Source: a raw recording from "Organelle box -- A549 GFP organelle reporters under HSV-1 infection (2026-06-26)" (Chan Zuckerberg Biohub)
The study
Live A549 human lung adenocarcinoma cells, each well carrying one GFP-tagged organelle marker, are left uninfected or given mCherry-tagged herpes simplex virus 1 (HSV-1) at MOI 3 and imaged on a spinning-disk confocal.

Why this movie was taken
It is one of 32 infected fields (wells B2, C2) with this marker, alongside 9 uninfected fields (well A2), in a collection following organelles during infection. It was not chosen for what it shows and may be uneventful. Four panels show one field: top left, GFP-tagged H2BC21 (chromatin marker), maximum projection that may not span the cells' whole depth; top right, label-free phase, one plane; bottom left, viral mCherry, which fills infected cells, one plane; bottom right, Hoechst (DNA), one plane. There are 7 frames, at 0, 3, 6, 9, 12, 15 and 18 h after virus addition; 0.352 µm per pixel. Cells can move, divide or detach unseen between frames. Contrast is fixed, with gamma 0.7; the brightest parts can saturate. Bleaching, drift and focus are uncorrected. Fields of one well may overlap and are not independent replicates.

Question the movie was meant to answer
Do the chromatin marker, DNA stain, cell shape and viral mCherry signal change over 18 h after virus addition and, if so, when and in which cells?

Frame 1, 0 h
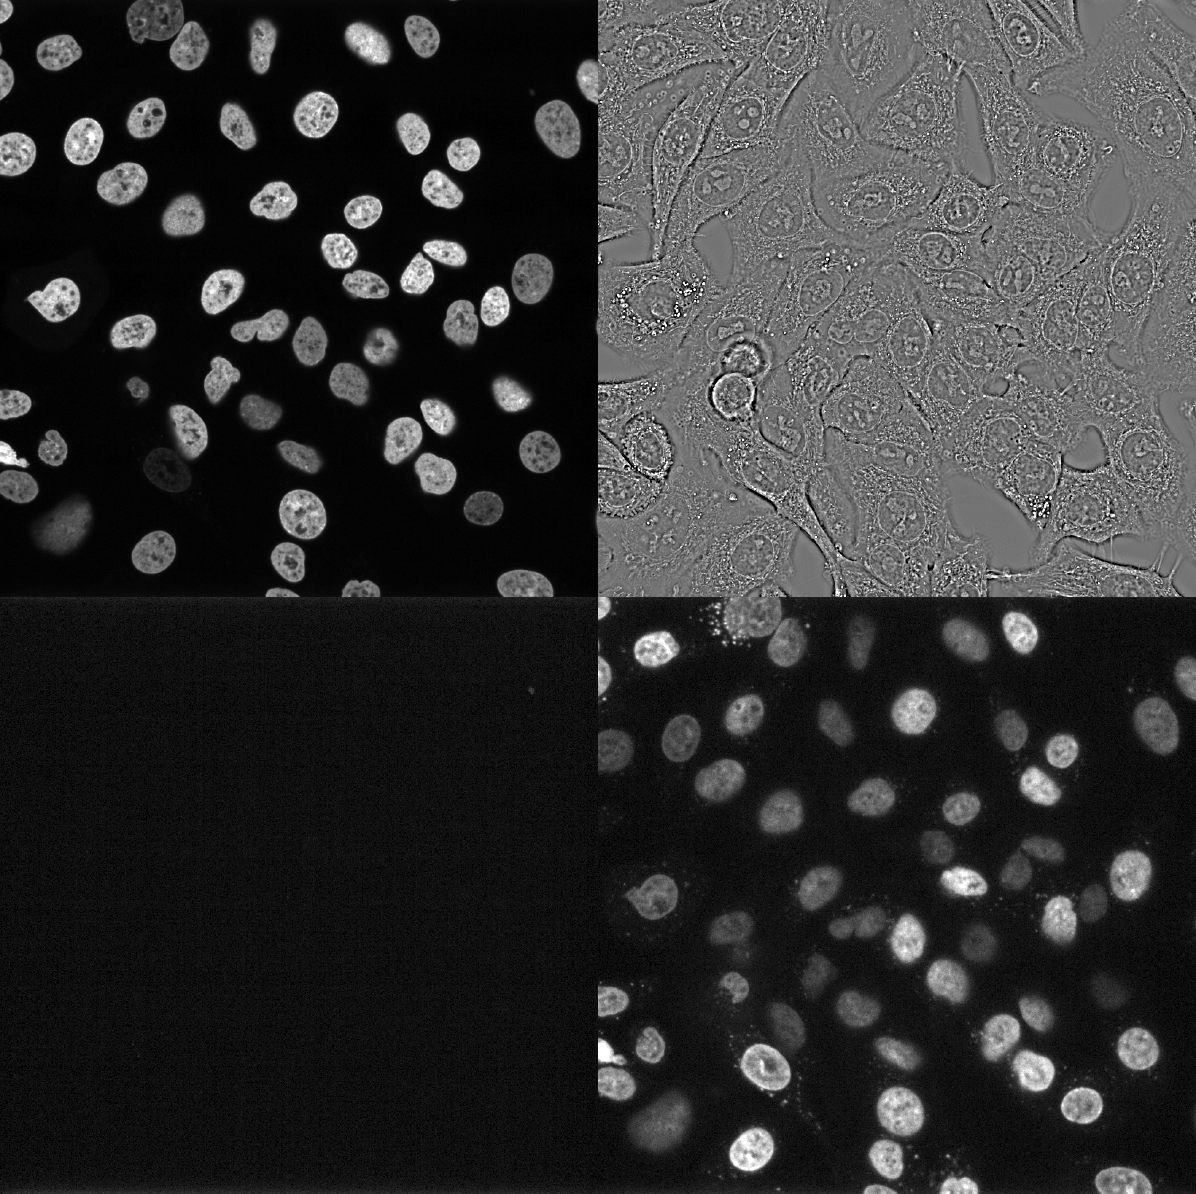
These A549 cells are an epithelial-like carcinoma sheet at the moment HSV-1 is added, and they still run their own nuclear programme. H2BC21-GFP is a core histone built into nucleosomes, so it reports where host chromatin lies. Hoechst binds DNA directly and could in principle also stain viral DNA. From other work, HSV-1 capsids dock at nuclear pores and release their genomes into the nucleus, where replication compartments grow and push host chromatin toward the nuclear rim. The experiment asks whether and when that happens here, with mCherry marking cells in which the virus is expressing genes.

No cell yet shows viral mCherry, as expected before viral gene expression. Most nuclei are smooth ovals whose chromatin fills the interior, except for dark holes that match the nucleoli seen in phase. H2B level differs between cells, probably from uneven transgene expression; Hoechst differs too, perhaps through uptake, DNA content or nuclear height in its single plane. The cells are flat and spread, with a few gaps between them. Some abnormalities precede infection: lobed or beaked nuclei, a heavily granular cell, and two rounded cells, one with a small, irregular nucleus that is probably dying rather than dividing.

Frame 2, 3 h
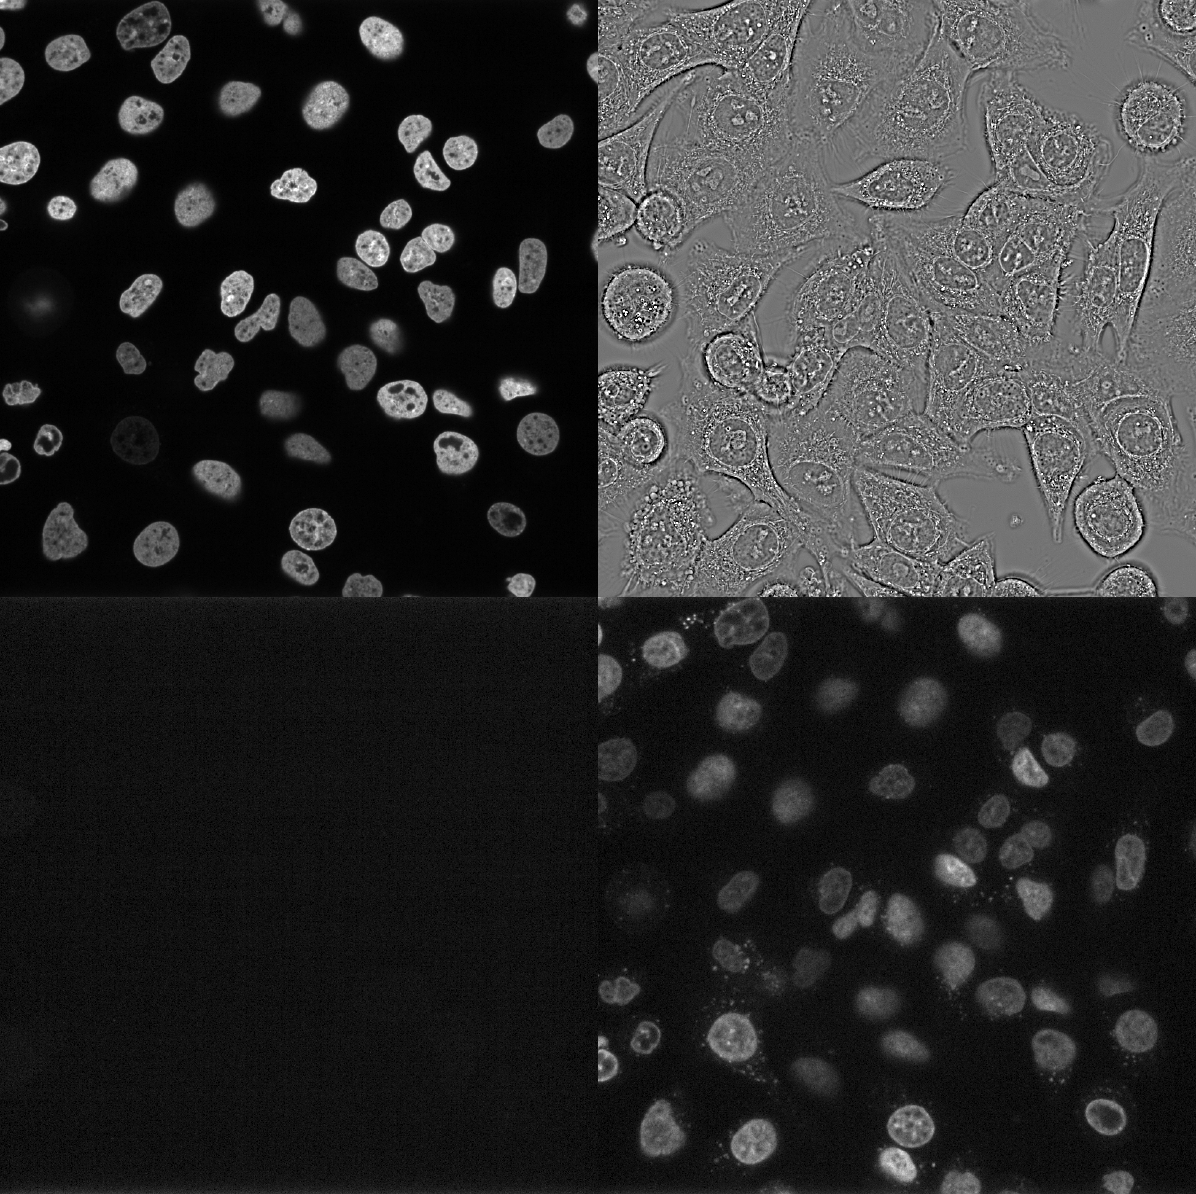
A subset of cells now begins to reorganise its chromatin, and some cells lose their spread shape, while viral mCherry is at most barely above background. Averaged over whole cells, a faint mCherry signal shows in a few: two at the field's edge, the rounded hollow-nucleus cell described next and probably one flat cell with a void. Several H2BC21-GFP nuclei have large dark voids with chromatin pressed to their edges, where most earlier nuclei had only small holes. In the dim nucleus of a cell that has rounded up, Hoechst also forms a rim around a hollow centre. Growing viral replication compartments could displace chromatin this way, but enlarged or fused nucleoli could too. In two flat cells with similar H2B voids, Hoechst stays more even, perhaps because its plane differs or because it stains non-nucleosomal DNA.

Several cells have rounded and gaps have widened, so adhesion is probably weakening. The link is loose: one large round cell keeps a filled nucleus, while some flat cells have voids. The beaked-nucleus granular cell has rounded, leaving its H2B a dim blur, probably out of focus. The earlier "probably dying" reading weakens: that small nucleus, if correctly matched, is now larger and more oval.

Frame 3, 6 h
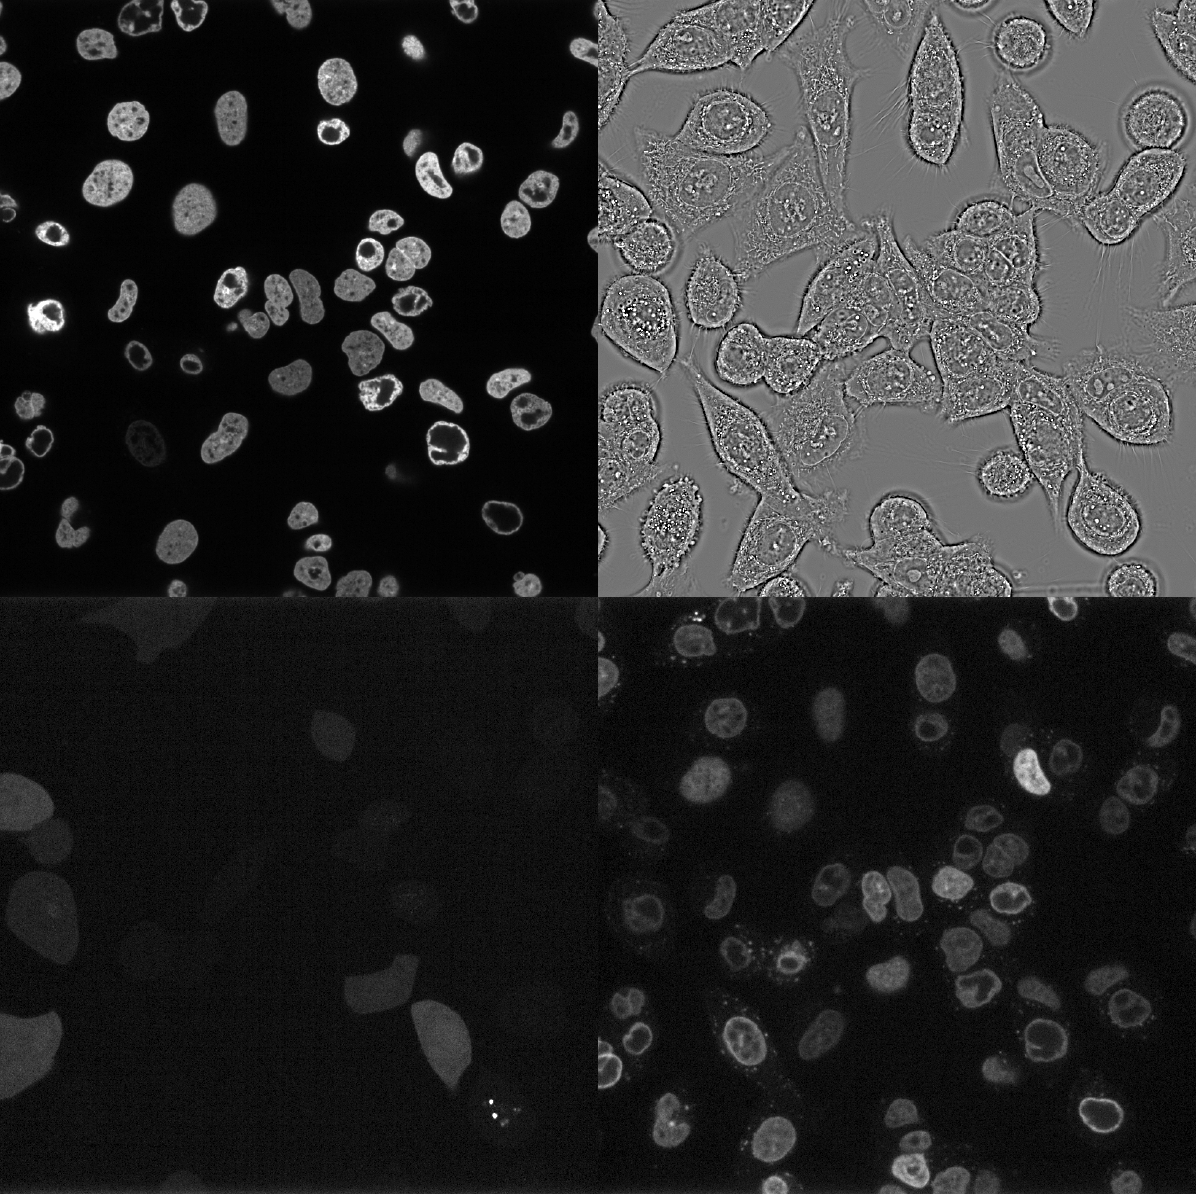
Infected cells now express viral genes well above background, and their nuclei are being remodelled. Diffuse mCherry fills about a quarter of the cells, and the clearest cases have hollowed nuclei: the two flat cells with H2B voids at 3 h are now positive, one with its chromatin reduced to a thin shell. Its Hoechst is now rim-like too, weakening the enlarged-nucleolus reading and fitting expanding replication compartments that displace host chromatin. Viral DNA itself is not evident in the voids.

Chromatin loss from the interior and mCherry level are not tightly coupled. The rounded cell with an early Hoechst rim is now almost empty inside, yet has little diffuse mCherry, only bright puncta of uncertain origin. Several flat, mCherry-dim cells keep filled nuclei, perhaps through later or no infection.

Gaps widen as more cells retract, probably from weakening adhesion. The nucleus blurred at 3 h is now sharp, bright and hollow in an mCherry-positive cell, supporting the focus explanation.

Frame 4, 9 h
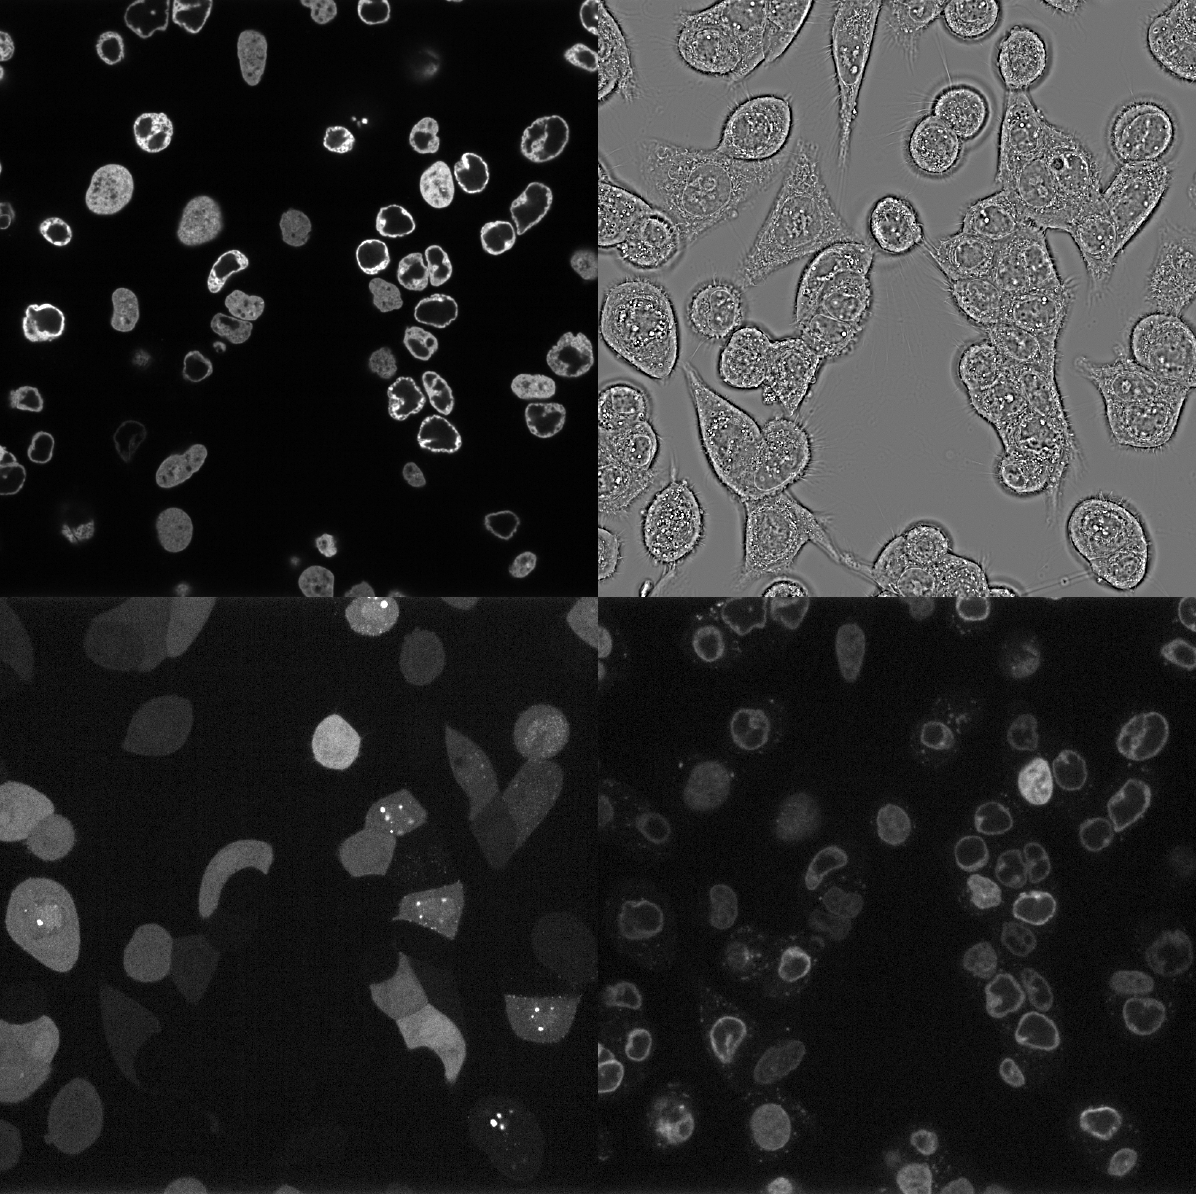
Infection has moved from a few cells to most of the field: viral gene expression rises sharply, and nuclear remodelling becomes common. In the tight cluster, several nuclei that were filled at 6 h now hold H2BC21-GFP in thin, uneven shells, and Hoechst largely follows, consistent with replication compartments pushing chromatin outward. The staggered onset probably reflects differences in dose or entry more than spread of new virus, though spread is not excluded.

mCherry level remains a poor guide to nuclear stage. A very dim H2B nucleus is now a nearly empty shell in a weakly positive cell, while one rounded cell, among the brightest, still has a small nucleus with a thick chromatin shell around the void it already had at 6 h. Bright mCherry puncta now appear in several cells, perhaps viral-protein accumulations or vesicles.

The bright-Hoechst nucleus lost its earlier central void and stays mCherry-dark. That void had matched its nucleolus in phase, so not every void is a replication compartment. Two large, flat, mCherry-dark cells also keep filled nuclei. Many other cells retract or round further.

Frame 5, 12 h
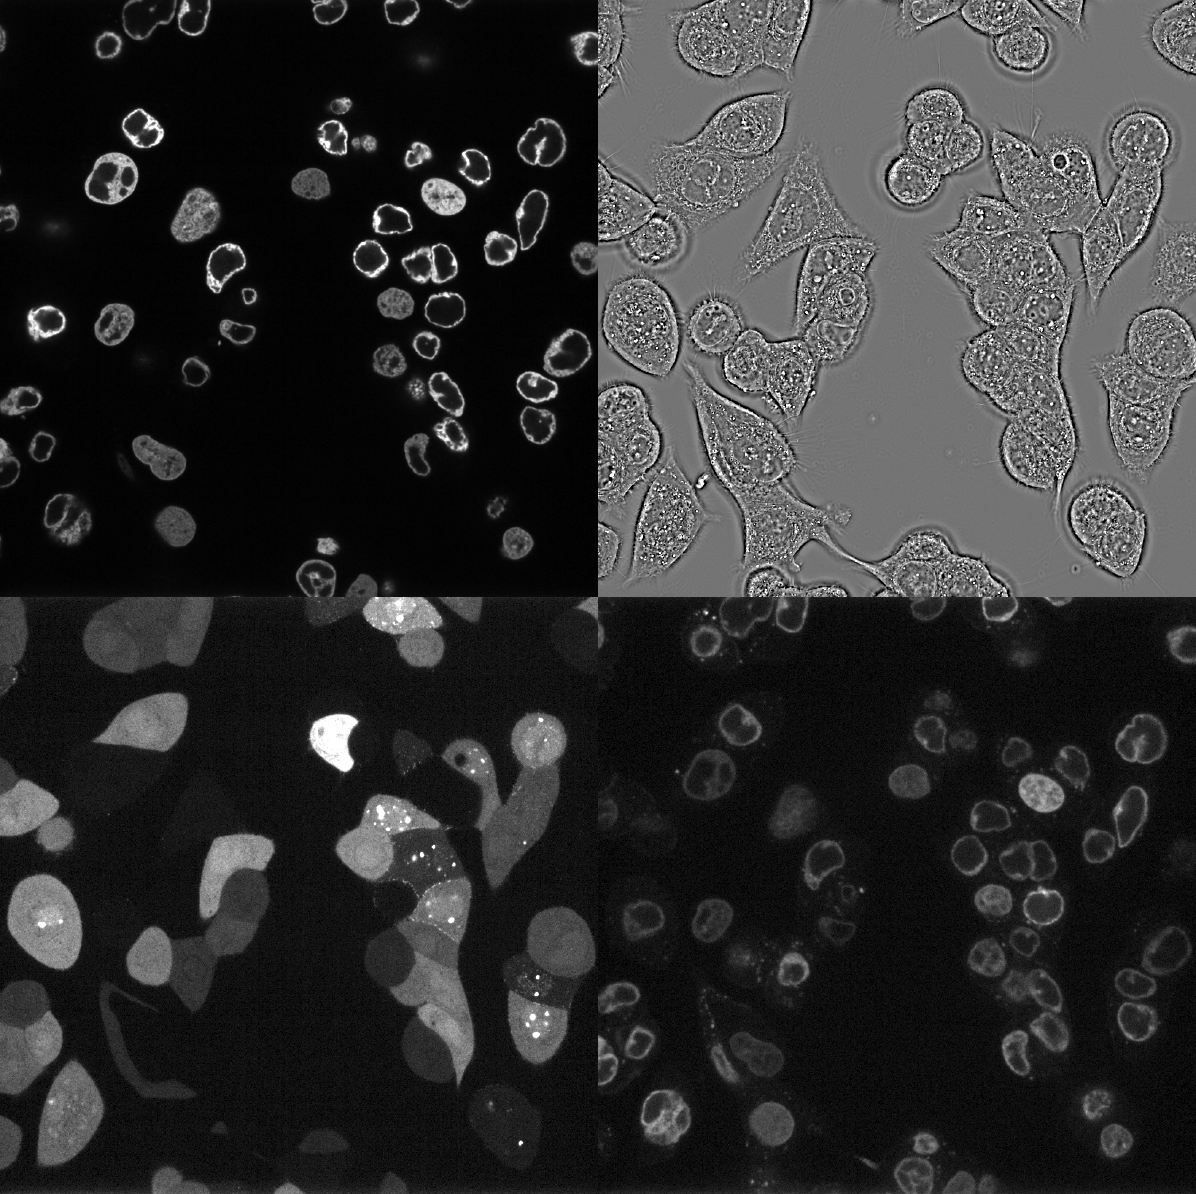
Infection deepens in cells already expressing viral genes and reaches nuclei that had lagged. mCherry rises in most positive cells and appears in more of the tight cluster. In the brightest cell, the cavity that already occupied the nucleus has enlarged and its chromatin shell has thinned, so remodelling goes on as viral expression climbs.

One large flat cell with a filled nucleus at 9 h now has several rounded voids, matched in Hoechst, while its mCherry is barely above background. This probably captures separate replication compartments before they merge, although enlarged nucleoli remain possible. The bright-Hoechst nucleus and several others stay filled in mCherry-dark cells, suggesting later, blocked or no infection.

Puncta now also outline borders between a dark, filled-nucleus cell and its infected neighbours. They could be viral material gathering at contacts, but spread is not shown.

Rounding is not one-way: two infected cells have regained pointed, spread outlines. The dim-H2B cell, in the plane imaged, is a thin crescent with a flattened nucleus, pressed aside or overlain by its rounded neighbour rather than shown to have shrunk.

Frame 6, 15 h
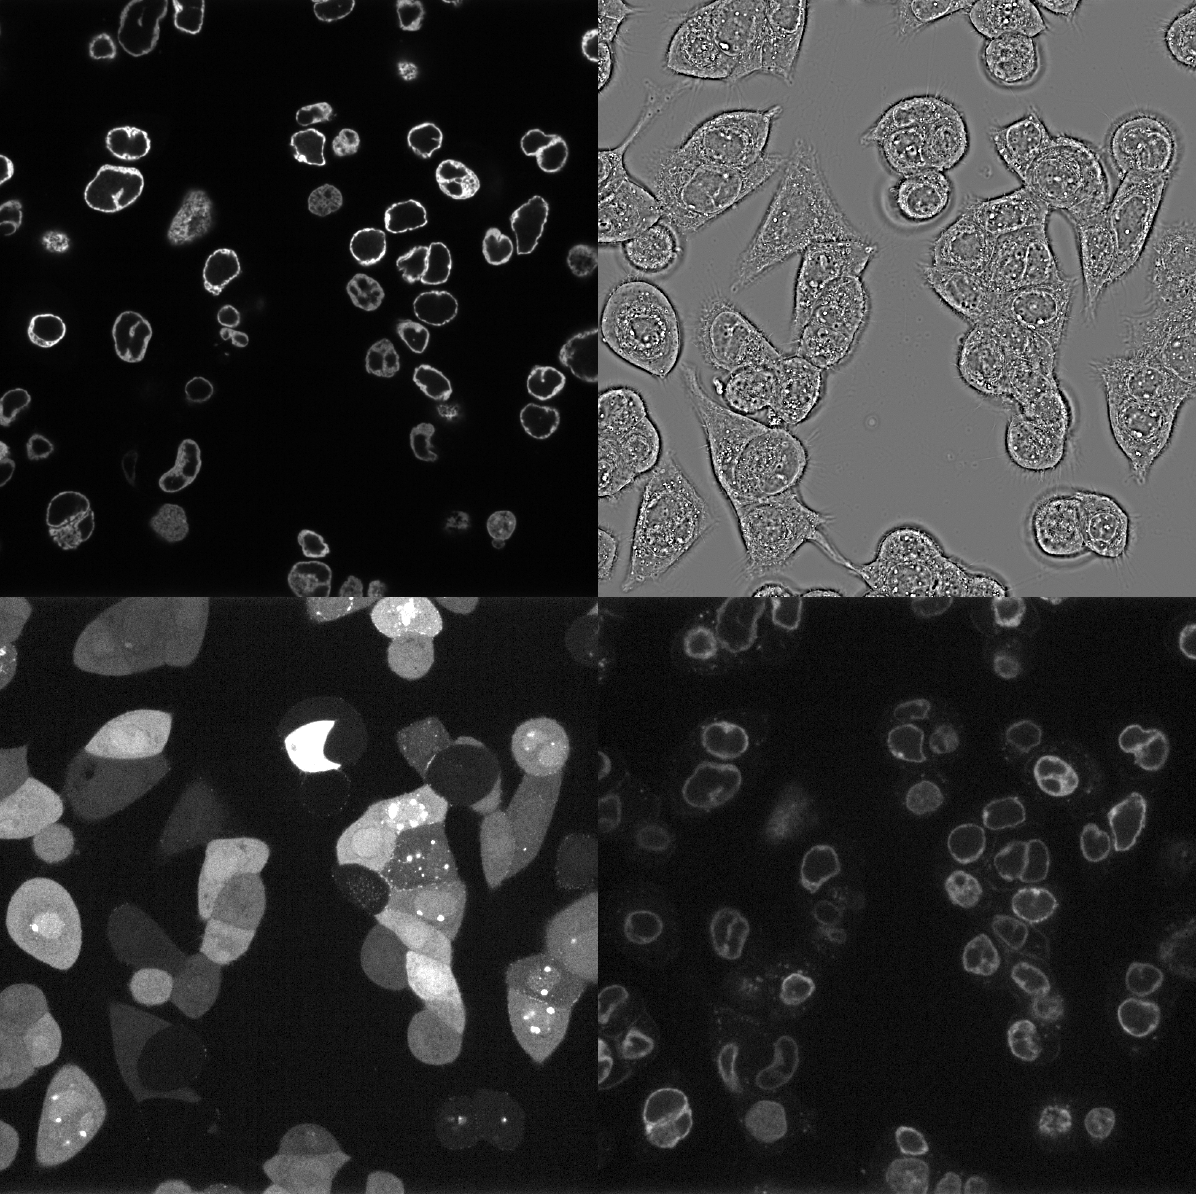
Infection is now overtaking the laggards: nuclei that resisted remodelling are opening, often before their cells express much viral mCherry. The flat nucleus with separate voids at 12 h now has one large cavity, a thin H2BC21-GFP shell and a residual spur of chromatin. That fits growing replication compartments fusing and makes separate enlarged nucleoli less likely.

The bright-Hoechst nucleus now holds several large voids in both chromatin signals, and the bean-shaped nucleus of the rounded cell pressed onto the dim-H2B cell has largely cleared, yet both cells remain nearly mCherry-dark. Late infection now looks more likely than none.

The cluster cell outlined by puncta at 12 h now carries many fine puncta, and its chromatin has broken into lobes around voids. Late infection from its neighbours is possible, but its source is not visible.

Shape still does not track nuclear stage: the bright-Hoechst cell has rounded, while another cell has flattened as its nucleus opened. A few nuclei stay filled, including one in a large flat cell whose mCherry is just rising.

